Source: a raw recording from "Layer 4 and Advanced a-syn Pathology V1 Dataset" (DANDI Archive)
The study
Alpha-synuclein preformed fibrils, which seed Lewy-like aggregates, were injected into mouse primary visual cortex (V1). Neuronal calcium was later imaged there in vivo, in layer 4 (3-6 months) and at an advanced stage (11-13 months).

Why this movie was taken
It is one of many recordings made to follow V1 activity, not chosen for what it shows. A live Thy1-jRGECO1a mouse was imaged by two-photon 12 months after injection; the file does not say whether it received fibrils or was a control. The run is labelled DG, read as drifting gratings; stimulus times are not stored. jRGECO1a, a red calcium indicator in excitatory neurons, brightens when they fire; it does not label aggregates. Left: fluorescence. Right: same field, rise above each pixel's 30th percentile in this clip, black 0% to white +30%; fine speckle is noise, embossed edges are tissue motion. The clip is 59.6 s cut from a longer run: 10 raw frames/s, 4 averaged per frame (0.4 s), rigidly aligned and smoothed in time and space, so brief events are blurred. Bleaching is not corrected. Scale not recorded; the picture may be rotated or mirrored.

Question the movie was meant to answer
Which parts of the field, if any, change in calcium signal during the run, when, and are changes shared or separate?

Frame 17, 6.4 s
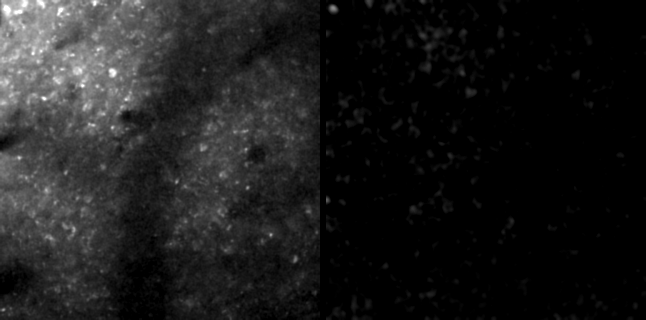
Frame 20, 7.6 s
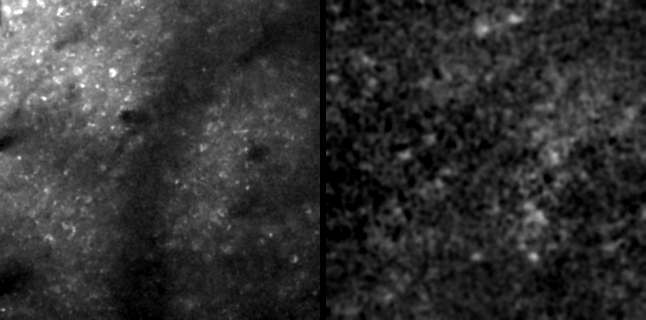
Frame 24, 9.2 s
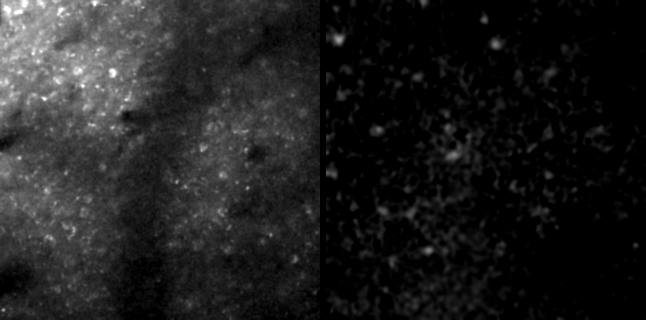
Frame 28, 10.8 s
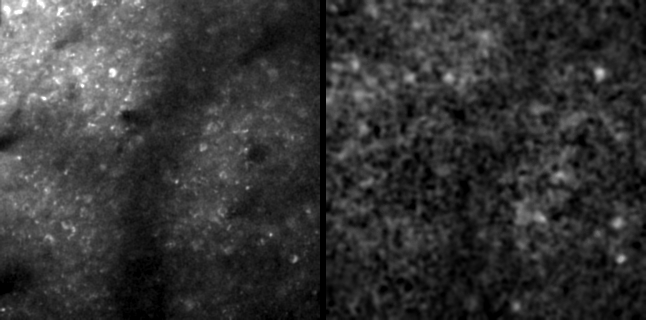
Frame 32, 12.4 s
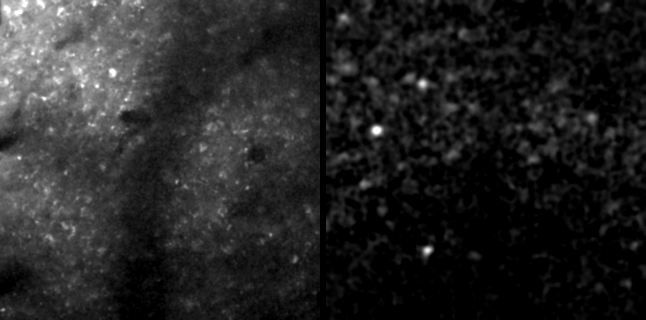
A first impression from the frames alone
Shared rises may progress across the tissue, starting and ending first in the far corner and lingering on the near side. Seen: the far corner is raised before or apart from the rest at 15.2, 18.8 and 38.4 to 38.8 s. It is already low while other tissue stays raised at 4.8, 8.4 and 30.0 s. The near side holds or rises late at 17.6, 45.2 to 45.6, 50.0 to 50.8 and 52.4 s. The notes describe these cases separately; together they suggest a spatial gradient of timing within the 4 s cycle. It is not invariable, since the corner is still raised after others at 37.2 s. Inference: possible causes are a travelling cortical wave, retinotopic timing of a moving or spatially limited stimulus, or early and late cells being distributed unevenly. The ring-shaped soma's apparent lead may then belong partly to its local tissue rather than to the cell.

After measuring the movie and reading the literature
One side of the field lags slightly
In one mouse's visual cortex, shared brightening runs roughly a quarter of a second earlier on one side of the field than on the other in two overlapping recordings (2 of 6 clips examined), but the data cannot say whether activity travels, regions simply respond with different shapes, or part of the lag is instrumental.

The first reader suspected that shared rises start and end first in the far, lower-right corner and linger on the left. I measured neuropil brightness in 64 tiles.

What counts against it comes first. The test the reader asked for, a 0.25 Hz phase map, slopes the right way but is within surrogates (p=0.53) and is unreliable on 15 cycles. The left lags in only 10 of 14 single cycles (p=0.18), from leading by 0.5 s to lagging by 1.4 s. Onsets are almost simultaneous (median 0.05 s, p=0.25); ends differ more (0.34 s, p=0.017), but another estimator reverses that contrast. The lag also exists outside the part locked to 4 s, so it is not specifically a within-cycle event.

What holds is a small, consistent asymmetry. At 12 of the 14 named times the ordering is as described. A broadband fit, validated on planted lags, gives 0.28 s across the field, right side earlier, beyond surrogates (p=0.0015) and of one sign in four of four quarters. The same mouse's other 12-month gratings clip gives 0.25 s, but it images partly the same tissue. Four other clips, including two other mice with gratings, show no significant gradient. The claim therefore covers one mouse, two overlapping fields.

Could processing have made it? Motion, clipping and pixel brightness did not. Averaging four frames and smoothing over time blur events equally everywhere, so they limit resolution without creating a gradient. Line scanning can add at most 0.1 s per field, but subtracting that much leaves a remainder that is not significant (p=0.17 and 0.11). The 60 s excerpt limits the cycle count.

The cause is untested. I lean towards neighbouring regions blending different response shapes: the corner's average cycle is brief and large, the left's is a low plateau with a late hump. A prediction test seemed to favour blending over delay, but simulated single waves gave the same result, so it decides nothing. An ordered stimulus delay and vessel darkening remain open. A classical cortical wave would be far too fast (0.11 to 0.8 m/s). The ring-shaped soma's local tissue is not early, so that inference is not supported.

No source paper was found and the record reports nothing similar. The nearest opened paper, PMC5519560, shows shared neuropil activity in mouse V1 weakening gently with distance; only the orderly lag is additional. Fibril status is unknown, so nothing follows about pathology. Stimulus times, full raw runs and a retinotopic map would settle it.

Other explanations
1. Ordered stimulus or retinotopic delay (about 20%). For: smooth gradient, constant sign, small gain from adding delay (0.008, near the 0.006 simulated for a -0.3 s/field wave), similar onset and offset lag in rec_16238636. Against: 10/14 cycles only; lag also in the part not locked to 4 s. Needs stimulus times and a retinotopic map, neither available.
2. Haemodynamic or optical contribution (about 15%). For: lag correlates with brightness in the main clip (rho 0.69) and inversely with amplitude (-0.68). Against: rho 0.23 and 0.06 in rec_16238636; dark band has intermediate lag. Cannot be excluded without a calcium-independent channel.
3. Scan skew as a large part (about 12%). Raw frames take 0.1 s, so at most 0.1 of the 0.28 s/field; but removing that much makes the remainder non-significant (p=0.17, 0.11). Against: no such x slope in the two other gratings mice or spontaneous clip (+0.04, +0.07, -0.01), if the scan orientation is shared. Overlap cannot decide tissue-locked against field-locked (r 0.85 and 0.90; residual maps -0.04 and 0.09).
4. Chance from slow, smooth noise (about 5%). Surrogates p=0.0015 and 0.0035 argue against; six clips were tested.
5. Classical cortical travelling wave (about 3%). Published evoked waves run at 0.11-0.8 m/s (PMC9376099), at most about 10 ms over a field of a millimetre or less (my assumption; scale unknown).

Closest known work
Nearest: PMC5519560 (opened in passages). Neuropil responses to moving gratings in mouse V1 layer 2/3 are strong, shared across the field, with noise correlation declining gently with distance (about 11% at 200 um). Same: shared neuropil signal that changes slowly with distance. Left as new: only the orderly lag in one mouse; no spatial lag in the passages read.
PMC9376099 (opened in passages): visually evoked 30-50 Hz and 3-6 Hz travelling waves, 0.8 and 0.11 m/s. Differs: electrical, far faster, hemisphere scale.
PMC6181368 (opened in passages): Thy1-jRGECO1a half-decay 110-180 ms after gratings. Indicator data only.
PMC8643497 (opened in passages): cortical imaging after striatal fibril seeding; keyword search for gratings, phase and waves found no such analysis.
PMC4521781 (not opened; abstract opening): voltage-dye lateral spread in mouse V1 after a current pulse.

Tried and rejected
- 0.25 Hz phase plane as proof: fails surrogates and misreads planted slopes.
- Edge-mix against delay prediction: looked decisive but simulated single waves reproduce it; withdrawn as evidence.
- Pure offset or duration gradient: off-minus-on beyond surrogates in main (p=0.003), absent in rec_16238636, reversed by a derivative-split fit.
- Cycle-aligned left-right z difference (t up to 4): partly mirrors the right side's larger locked amplitude.
- Overlap registration to separate tissue from field: both maps near-linear, undecided.
- Recurrence of the left-right difference over 4-40 s (orientation sequence): no clear repeat in both clips.
- Ring soma's lead explained by local tissue: its tile has lag about 0 (-0.01 s); soma 0.25 Hz phase trails its surround by 0.66 s, though its firing is sparse. Link not supported.
- Not run because not available: full raw runs at 10 frames/s, stimulus times, retinotopic map, calcium-independent channel.

